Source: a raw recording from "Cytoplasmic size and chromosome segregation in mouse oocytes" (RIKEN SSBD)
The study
The authors artificially halve or double the cytoplasm of mouse oocytes, film controls alongside, and ask whether cytoplasmic size affects the acentrosomal spindle and chromosome segregation in meiosis I.

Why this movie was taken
It is one recording of many, collected to compare oocytes of different cytoplasmic size. Whether this oocyte was halved, doubled or a control was not recorded, and it was not chosen for what it shows. Left panel: confocal fluorescence, maximum projection of 11 planes 4 µm apart. The archive names no markers; green (EGFP) is probably spindle microtubules and magenta (mCherry) probably chromosomes, both inferred. Right panel: transmitted light, middle plane only. 162 frames, about 5.17 min apart, 0 to 831.9 min; the field is 53 µm wide (0.119 µm per pixel in the data). The stage at the first frame is not recorded. Jumps of the whole field are probably the microscope re-centring on the chromosomes. Images are smoothed, gamma 0.8, with one fixed contrast per channel, so a weak channel can show mostly background. Bleaching is uncorrected. 15 frames are missing and appear black.

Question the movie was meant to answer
How do the spindle and chromosomes behave over time in this oocyte, for comparison with oocytes of other cytoplasmic sizes?

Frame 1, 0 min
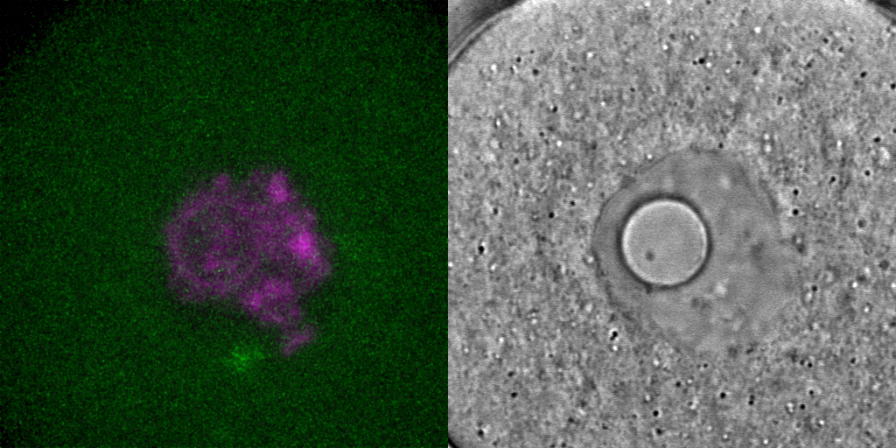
This mouse oocyte is still in prophase I arrest, or just leaving it. Its large nucleus, the germinal vesicle, stands out as a smooth region in granular cytoplasm and holds one round nucleolus about 10 µm wide. The envelope is sharp beside the nucleolus but harder to trace on the opposite side, which could mean early breakdown or just a tilted edge in this single plane.

The chromatin (probable mCherry label) rings the nucleolus and gathers into brighter clumps elsewhere, resembling the surrounded-nucleolus state of fully grown, meiotically competent oocytes. No spindle exists yet: the probable microtubule signal is diffuse except for one focus near the nucleus, probably an acentriolar microtubule-organising centre (MTOC).

In other mouse oocytes, Cdk1 activation dissolves the envelope, MTOCs fragment and microtubules assemble around the condensing bivalents. Without centrosomes, a ball of microtubules slowly becomes bipolar, aligns the bivalents, moves to the cortex and separates homologues, and one set leaves in a polar body. The experiment asks how cytoplasmic volume alters this, since it sets the supply of spindle components and dilutes nuclear factors and checkpoint signals. The visible edge arcs suggest a cell roughly 70 µm across, near normal size, but that cannot establish its treatment.

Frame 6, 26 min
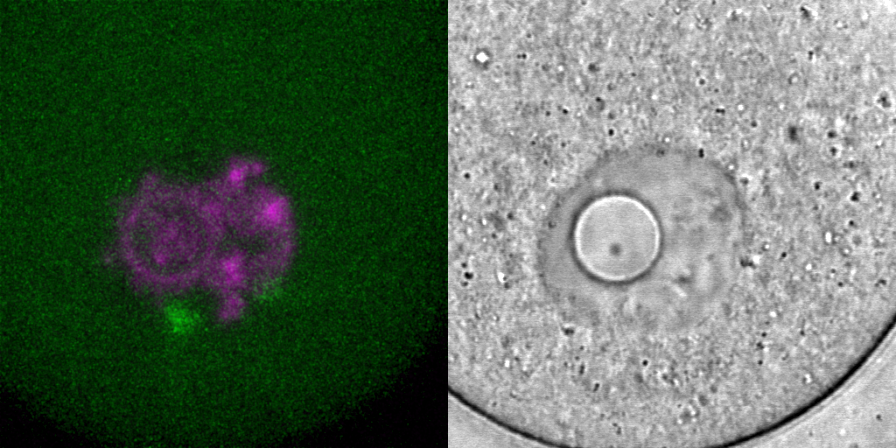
The oocyte is preparing its microtubule-organising material while the nucleus still holds. A second, weaker microtubule focus appears beside the nucleus by 10 min and persists, and the original focus ends brighter and more compact. Probably MTOCs are gaining nucleating activity as Cdk1 and its partner kinases start up. Whether the second focus split off, formed anew or came into the imaged depth cannot be told.

The envelope can be followed much further round at 16 min, so the earlier hint of breakdown was probably just the plane. At 26 min the outline is more irregular and hard to trace on one side, but the nucleus still excludes cytoplasmic granules and keeps its nucleolus, so breakdown is not established. Chromatin clumps look somewhat more distinct around the nucleolus, perhaps early condensation.

The nucleus also now lies nearer one stretch of cell edge, roughly 10 µm off centre. It may have moved through the cytoplasm, where actin and microtubules can both act on nuclear position, though rolling of the oocyte could produce the same view.

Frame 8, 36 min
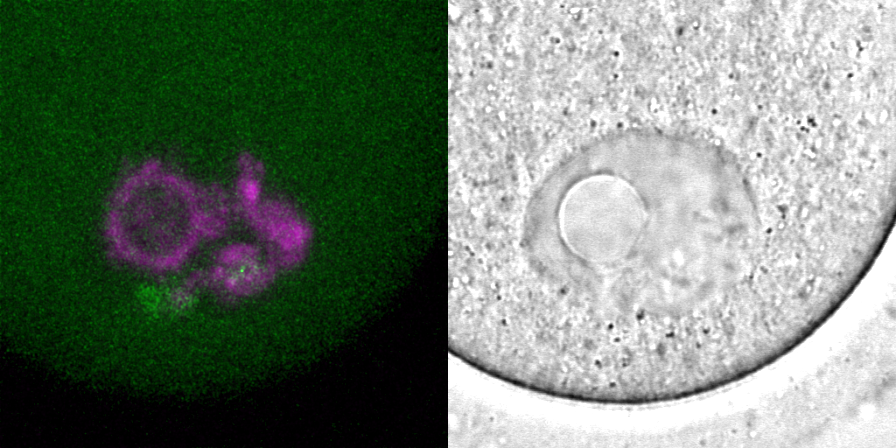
The nucleus is still intact at 31 min, when nearly its whole outline can be traced, so the irregular edge at 26 min was not breakdown. The envelope does seem to be losing its roundness: it bulges to a blunt corner at 31 min, and by 36 min the side below the nucleolus is dented and hard to follow, while the opposite side stays smooth. The dent lies near the main MTOC, which has spread into a broader, dimmer patch. In other mouse oocytes, dynein stretches MTOCs along the envelope just before breakdown, and microtubules can deform it. That may be happening here, though a change of plane could contribute.

The second microtubule focus now appears as specks overlapping a loop of chromatin. In a projection these may lie above or below the nucleus, so they do not show microtubules inside it.

Chromatin is gathering into thicker masses, with a clearer rim around the nucleolus, consistent with continuing condensation. The nucleolus stays about 10 µm wide, with no sign of dissolving yet.

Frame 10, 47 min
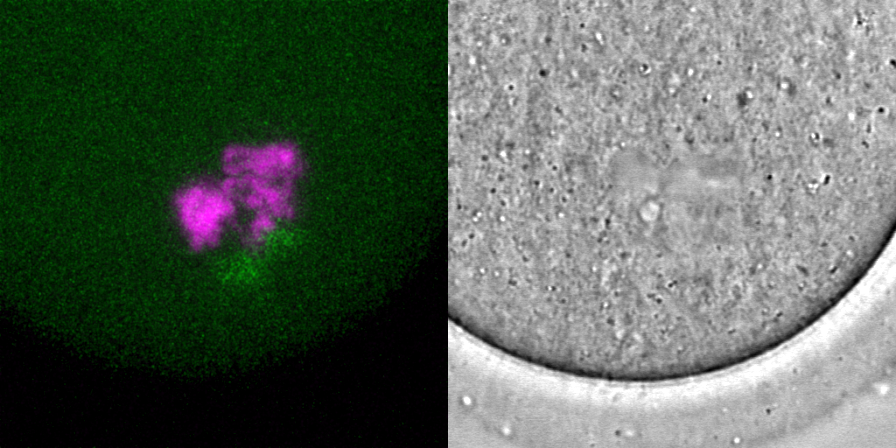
The nuclear envelope breaks down between 36 and 41 min, so the oocyte is now in prometaphase I. By 41 min the sharp outline and round nucleolus are gone, leaving a ragged clear area. By 47 min granular cytoplasm has filled most of it, mixing nuclear contents into a volume that cell size would set. Cdk1 activity probably drives both the envelope's loss and nucleolar disassembly.

With the nucleolus dissolving, the chromatin around it collapses: the ring shrinks from about 12 to 7 µm by 41 min, then becomes a solid clump. A small round body there may be a nucleolar remnant or just a vesicle. The other chromatin first resolves into separate pieces, probably condensing bivalents, then draws together. Loss of nuclear space, actin or microtubules could each contribute to this gathering.

Microtubules are faint at 41 min but form two fuzzy patches by 47 min, both on the chromosomes' side facing the nearer cell edge. They probably grow from MTOCs now exposed to nuclear assembly factors. No microtubule ball or spindle axis exists yet.

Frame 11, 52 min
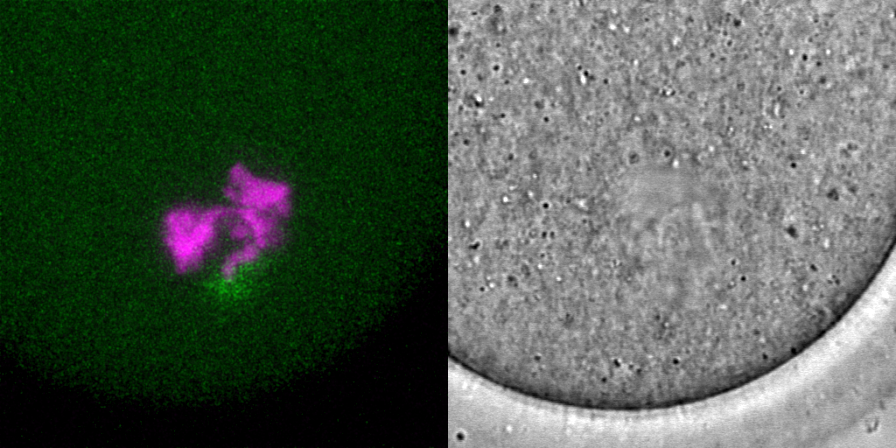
The oocyte is in early prometaphase, with chromosomes starting to engage microtubules but no spindle yet. The two microtubule patches of 47 min have become one main focus, with a fainter extension along the neighbouring chromatin. The MTOCs may have clustered, or one may have weakened or now overlap the other in projection. A chromatin strand reaches the focus, perhaps a bivalent being drawn in or simply the site where chromatin promotes microtubule growth; the projection cannot prove contact.

The chromosomes rearrange without packing tighter. They still span about 15 µm, so the gathering seen earlier has paused. The former nucleolar clump becomes angular and joins the other mass through a thin arc around a gap, suggesting bivalents being pulled or pushed apart locally.

The small round body has left the middle plane, by dissolving or drifting, and only a small smooth remnant of the nuclear area persists. Chromosomes and cell edge shift together, so there is no real movement toward the cortex.

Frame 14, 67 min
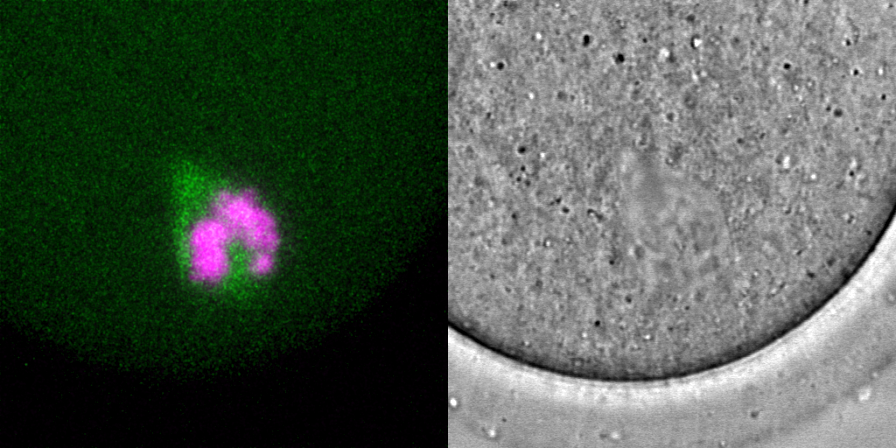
The oocyte has begun building its microtubule ball, with the chromosomes drawing together against it. A second microtubule array, faint at 62 min, becomes a bright wedge by 67 min, running along one flank of the chromosomes and away from the nearer cell edge. The earlier focus spreads into a gap in the chromatin. MTOCs probably seed this growth, helped by Ran-GTP around the chromatin. Two arrays are not yet two poles, as no axis is clear.

The chromosomes tighten from about 15 to 11 µm across, mostly by 62 min, and by 67 min their two masses merge into a horseshoe around microtubules. Microtubule attachment or motor forces probably pull them in. The granule-poor zone now has a wedge outline matching microtubules plus chromosomes, so it is probably the nascent spindle excluding organelles rather than only leftover nuclear space.

The chromosomes also lie about 5 µm nearer the cell edge, but rolling or a focus change could account for this, so migration is unproven.

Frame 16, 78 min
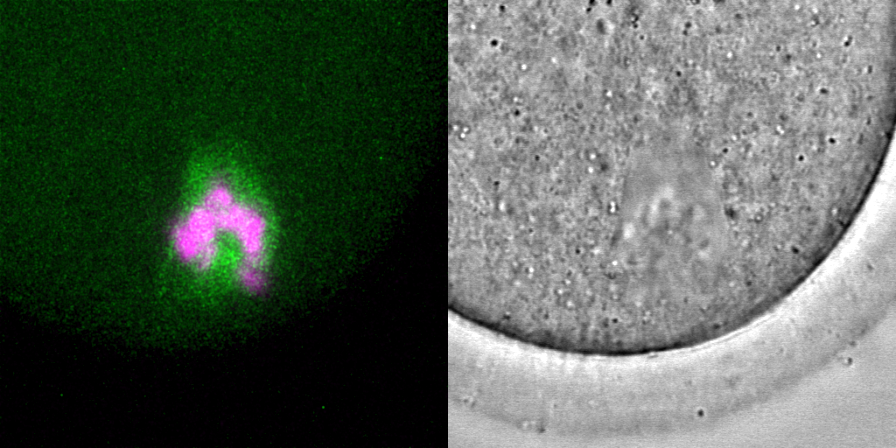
The microtubule ball is growing around the chromosomes. By 72 min the flanking wedge has become a cap over the horseshoe's closed side, away from the nearer cell edge, and microtubules in its gap have spread toward that edge. By 78 min they also line one outer flank. Ran-GTP-driven assembly near chromatin and MTOC nucleation could both contribute, and the wedge's shift to a cap may partly reflect the whole assembly turning.

The chromosomes stay arched around the microtubules rather than aligning. Their main mass remains about 11 µm wide, but by 78 min a dimmer piece trails from one arm, probably a bivalent pulled outward or lying at another depth. Attachments are probably still unstable, as in other mouse oocytes at this stage.

The array is now somewhat longer than wide, roughly 20 µm, and the granule-poor zone lengthens with it, supporting organelle exclusion by the nascent spindle. Without two defined poles, this elongation does not establish bipolarity.

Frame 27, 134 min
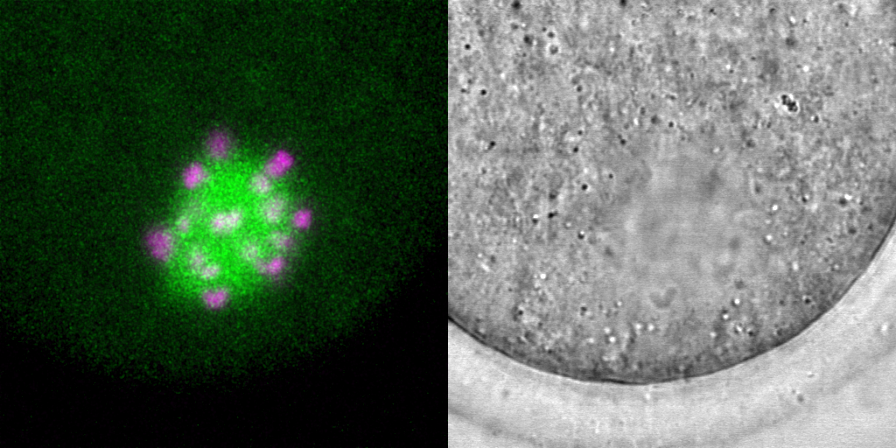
The oocyte has gone from a small microtubule array to a full ball, and its bivalents have separated and spread over it. By 88 min the arched chromatin resolves into distinct bodies around a microtubule-filled centre. Microtubule signal then rises strongly by 103 to 114 min without matching brightening of the cytoplasm, so polymer is probably accumulating, with Ran-GTP and MTOCs the likely drivers.

As the ball grows, the chromosome set widens steadily, from about 11 to 20 µm. By 134 min several bivalents rim the ball while others overlap it, probably lying on its near or far surface. In other mouse oocytes, chromosome arms are pushed outward along microtubules, probably by chromokinesins, before an equatorial belt forms. That probably applies here, though no belt is clear yet.

The array rounds up to about 15 by 13 µm by 93 min, so the elongation at 78 min was not lasting bipolarisation. By 134 min the ball is about 20 by 16 µm, only slightly longer than wide and without defined poles. The chromosomes, about 12 µm from the cell edge at 78 min, now lie about 18 µm from it, arguing against early cortical migration.

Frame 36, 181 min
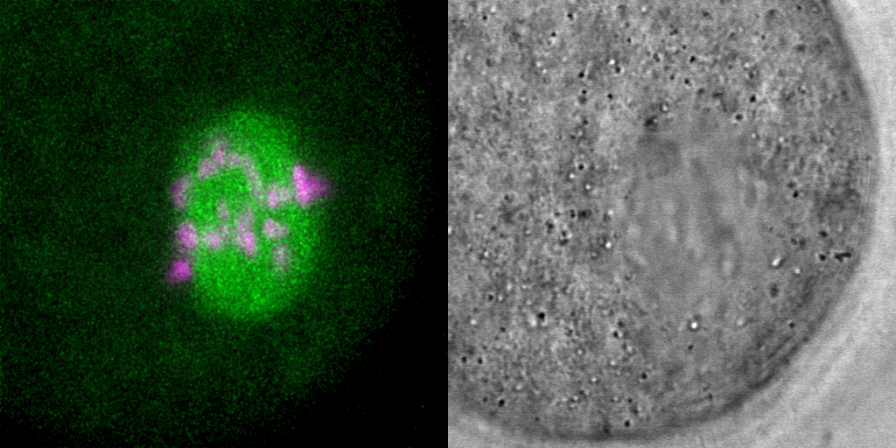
The microtubule ball has become an elongated spindle with two broad ends, and the bivalents are sorting toward its middle. The ball stretches only slowly at first, to about 21 by 16 µm at 145 min, then lengthens faster between 150 and 165 min. By 165 min, about 2 h after envelope breakdown, it is about 25 µm long while its width has hardly changed. The organelle-poor zone lengthens along the same axis, so bipolarisation now looks real. In other mouse oocytes, kinesin-5 drives MTOC fragments apart after envelope breakdown, before they are sorted to the two poles (PMC4501430); that is probably happening here.

Bivalents cluster along the flanks and centre at 165 min, several stretched along the spindle axis as if pulled toward both ends, but a few still lie near the poles. By 181 min the poles are clearer of chromatin and the stragglers seem to have moved inward. The remaining arch may be a tilted prometaphase belt, so alignment is incomplete.

The spindle lies about 20 µm from the nearest part of the cell outline, with no sign of approaching it. The cell edge blurs in the middle plane after about 140 min, so the spindle probably no longer lies level with the widest part of the oocyte.

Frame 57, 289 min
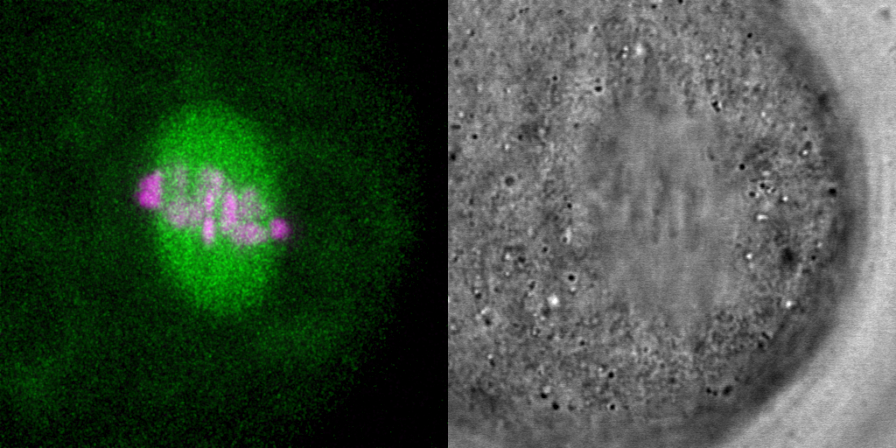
The oocyte has reached metaphase I or close to it, with its bivalents aligned across a bipolar spindle. At 196 and 217 min they still form a wide ring, and at 217 min the spindle looks shorter and rounder, probably because it is tilted. This supports the earlier idea of a tilted prometaphase belt. By 238 min, about 3.3 h after envelope breakdown, they form a band with one straggler, so both congression and the spindle turning side-on probably contribute.

From 253 min many bivalents stretch along the spindle axis, matched by parallel rods in transmitted light. Kinetochores are probably pulling homologues toward opposite poles while chiasmata and cohesin resist, though attachment itself is not visible. At 289 min the band is about 9 µm deep and the homologues have not separated, consistent with an active checkpoint or still-maturing attachments.

The spindle stays a broad-ended barrel, about 25 by 15 µm. Its centre is now about 24 µm from the nearest part of the cell's widest outline, a few µm farther than at 181 min, so it is not approaching that cortex. The cell edge in the middle plane is blurred and lies inside that outline, so the spindle is probably above or below the oocyte's widest part, and its distance from the cortex over or under it is unknown.

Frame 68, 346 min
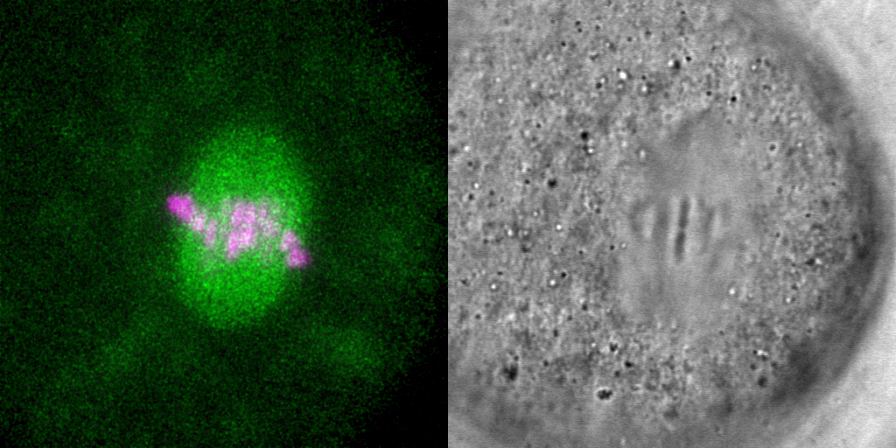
The oocyte is holding in metaphase I, about 5 h after envelope breakdown, with its homologues still joined while the plate keeps adjusting. The spindle remains a broad-ended barrel of about 25 by 15 µm, so microtubule growth and loss are probably balanced.

The bivalents are not static. At 310 min one piece of chromatin reaches about 7 µm from the plate toward one pole, but no such outlier remains by 326 min. Probably a bivalent was pulled poleward and then returned, or was briefly stretched, as unequal kinetochore forces were corrected. Central bivalents form long axial rods at 326 and 336 min, then look shorter at 346 min, when the central band is about 7 µm deep. Tighter alignment or a change of tilt could explain this.

Outer bivalents stay at or beyond the spindle flanks, and the plate often runs oblique to the axis. Continued checkpoint signalling would fit the delay but is not visible. The spindle still lies parallel to the nearer cortex, with no clear migration.

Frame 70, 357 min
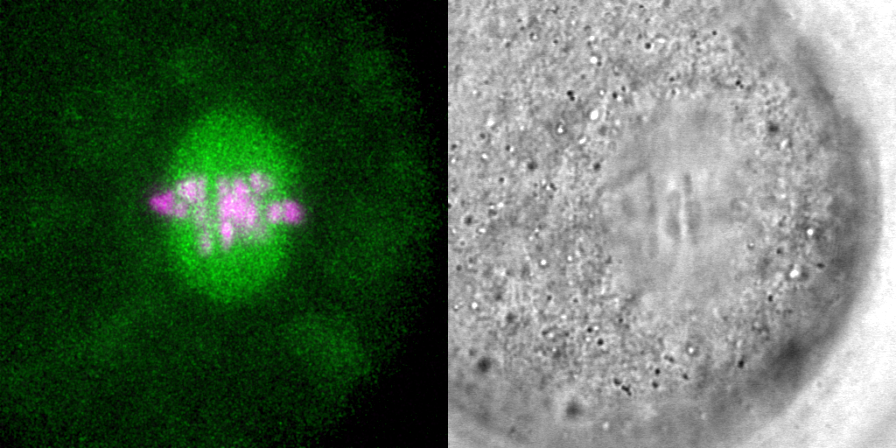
The oocyte remains in metaphase I, about 5.2 h after envelope breakdown, and its plate now lies more squarely across the spindle. The oblique line joining the outermost bivalents swings by nearly 20°, mostly by 351 min, while the spindle axis turns less. Bivalents therefore probably shifted along the spindle as forces toward the two poles rebalanced, although rolling of the spindle about its long axis could contribute.

Central bivalents lengthen again: their band deepens from about 7 to 10 µm, and by 357 min it resolves into discrete bodies, with long axial rods in transmitted light. The compact band at 346 min was therefore not lasting tightening. Some chromatin extends toward one pole, but no two sets are moving apart, so chiasmata and cohesin probably still hold homologues against kinetochore pull.

The outer bivalents stay at the flanks. The spindle keeps its size and remains parallel to the nearer cortex, its centre about 24 µm from it, so migration is still not evident.

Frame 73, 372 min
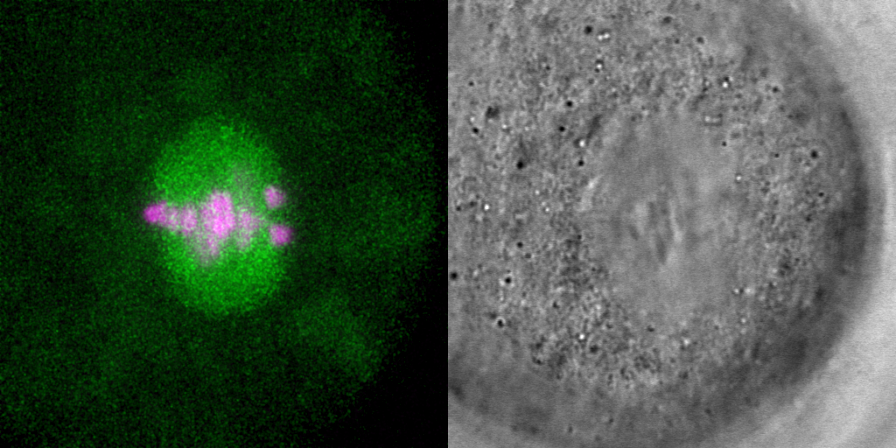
The oocyte stays in metaphase I, about 5.5 h after envelope breakdown, while individual bivalents keep shifting within the plate. The clearest change is at the flank facing the nearer cortex. One bright body there at 362 min becomes an elongated mass at 367 min, and by 372 min two separate bodies lie about 4.5 µm apart along the spindle axis. They could be two bivalents no longer overlapping, one strongly stretched bivalent with a dim link, or homologues parting early. With no kinetochore marker, and only one frame showing the gap, separation cannot be claimed.

At the opposite flank, chromatin looks two-lobed along the axis at 362 min but is a single compact body by 372 min, so changes in stretch or orientation seem reversible. Central bivalents remain at the equator as axial rods, so this is not anaphase.

The spindle keeps its size and its distance of about 25 µm from the nearer cortex, so microtubule turnover still looks balanced and migration is still not evident.

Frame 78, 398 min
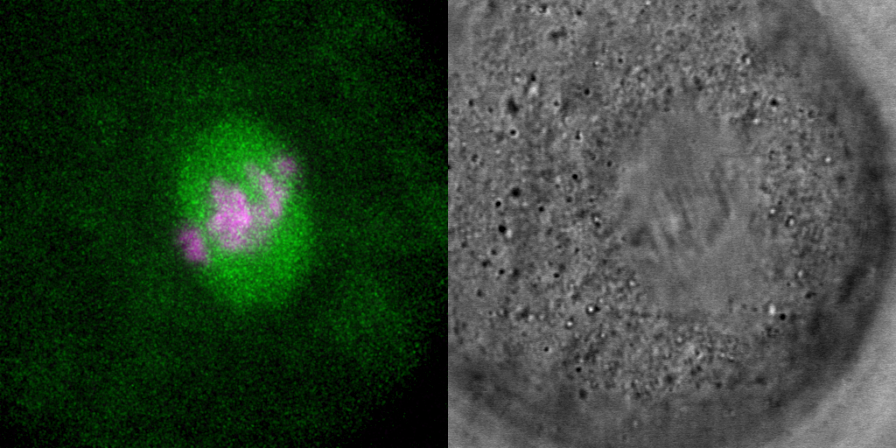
The oocyte is still in metaphase I, about 6 h after envelope breakdown, with its bivalents under tension but the homologue sets unseparated. The pair of bodies at the cortex-facing flank is dimmer at 377 min, and from 382 min only one compact body sits there. This argues against lasting homologue separation: a bivalent may have recoiled, or one body may have joined the neighbouring chromatin or turned out of view.

Central bivalents form axial rods again from 382 min, consistent with opposing kinetochore pulls resisted by chiasmata and cohesin. At the opposite flank, one body lengthens to about 5 µm by 393 min, probably as it stretches or reorients.

The line joining the outer bodies turns oblique at 377 min, partly recovers, then tilts by roughly 25° more between 393 and 398 min, more than the spindle axis does. Force rebalancing or spindle rolling could explain this. Neither spindle size nor its distance from the nearer cortex changes clearly, so elongation and migration are still not evident.

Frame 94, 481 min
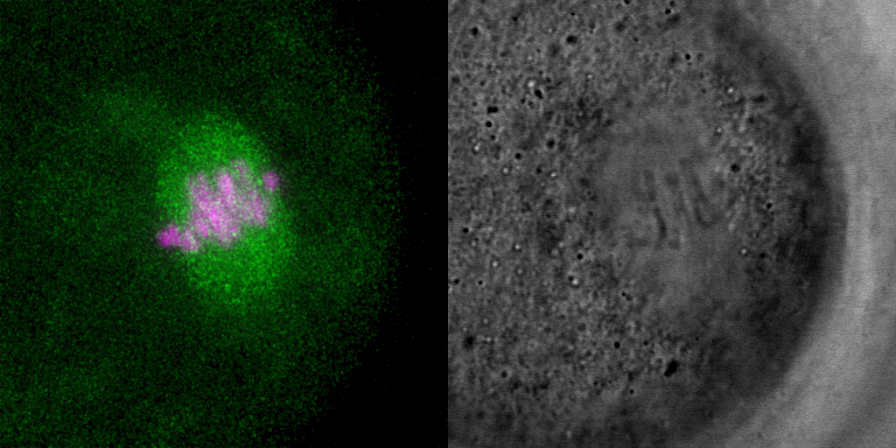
The oocyte remains in metaphase I, about 7.4 h after envelope breakdown, with all its homologues still joined. The oblique plate of 398 min lies nearly square across the spindle by 413 min, so that tilt was a reversible swing. At 455 min the central bivalents resolve into discrete axial rods, some about 7 µm long, with no gap opening at the equator, so chiasmata and cohesin probably still resist kinetochore pull. By 481 min the spindle and its rods have turned together, while the line of outer bodies tilts further, suggesting whole-spindle rotation plus local shifts. The outermost chromatin on the flank away from the nearer cortex protrudes beyond the microtubules.

The spindle keeps its length of about 23 µm. Its centre comes closer to the nearer cortex, from about 24 to 20 µm by 439 min, then holds there. This could be an early, actin-driven drift, but it is sideways rather than pole-first, and rolling or focus change could explain it.

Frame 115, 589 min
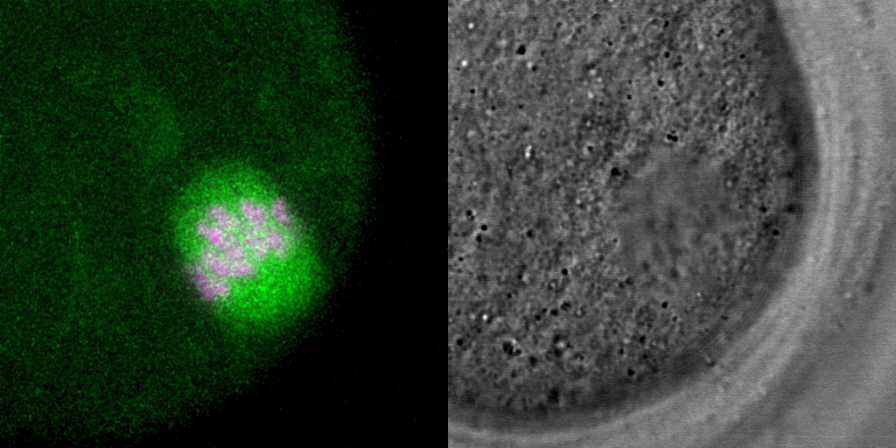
The oocyte's spindle comes close to the cortex, one pole leading, while still in metaphase I, about 9.2 h after envelope breakdown. Its axis turns by about 15° by 486 min, but it comes little nearer the cortex until about 527 min. Between 527 and 537 min the chromosomes come about 4 µm nearer the cell outline, and at 589 min they are about 13 µm from it. The leading pole's gap falls from about 11 to 3 µm, and the spindle points within roughly 35° of straight at the cortex. The organelle-poor zone moves too. In other mouse oocytes, an actin network carries the spindle to the cortex before anaphase (PMC7341875); actin is not labelled here. Rolling of the oocyte may account for part of the approach, because the spindle looks about 3 µm shorter in the same minutes and the blurred cell edge sharpens somewhat by 589 min, as if the spindle had come back toward the level of the cell's widest part.

Bivalents remain a broad equatorial band about 10 µm deep, resolving into discrete bodies with no clear gap between homologue sets, so anaphase is not evident. The microtubule signal rises, slightly more in the cortex-facing half, but the cytoplasm brightens in proportion. A shallower imaging depth or more labelled protein therefore explains it better than added polymer.

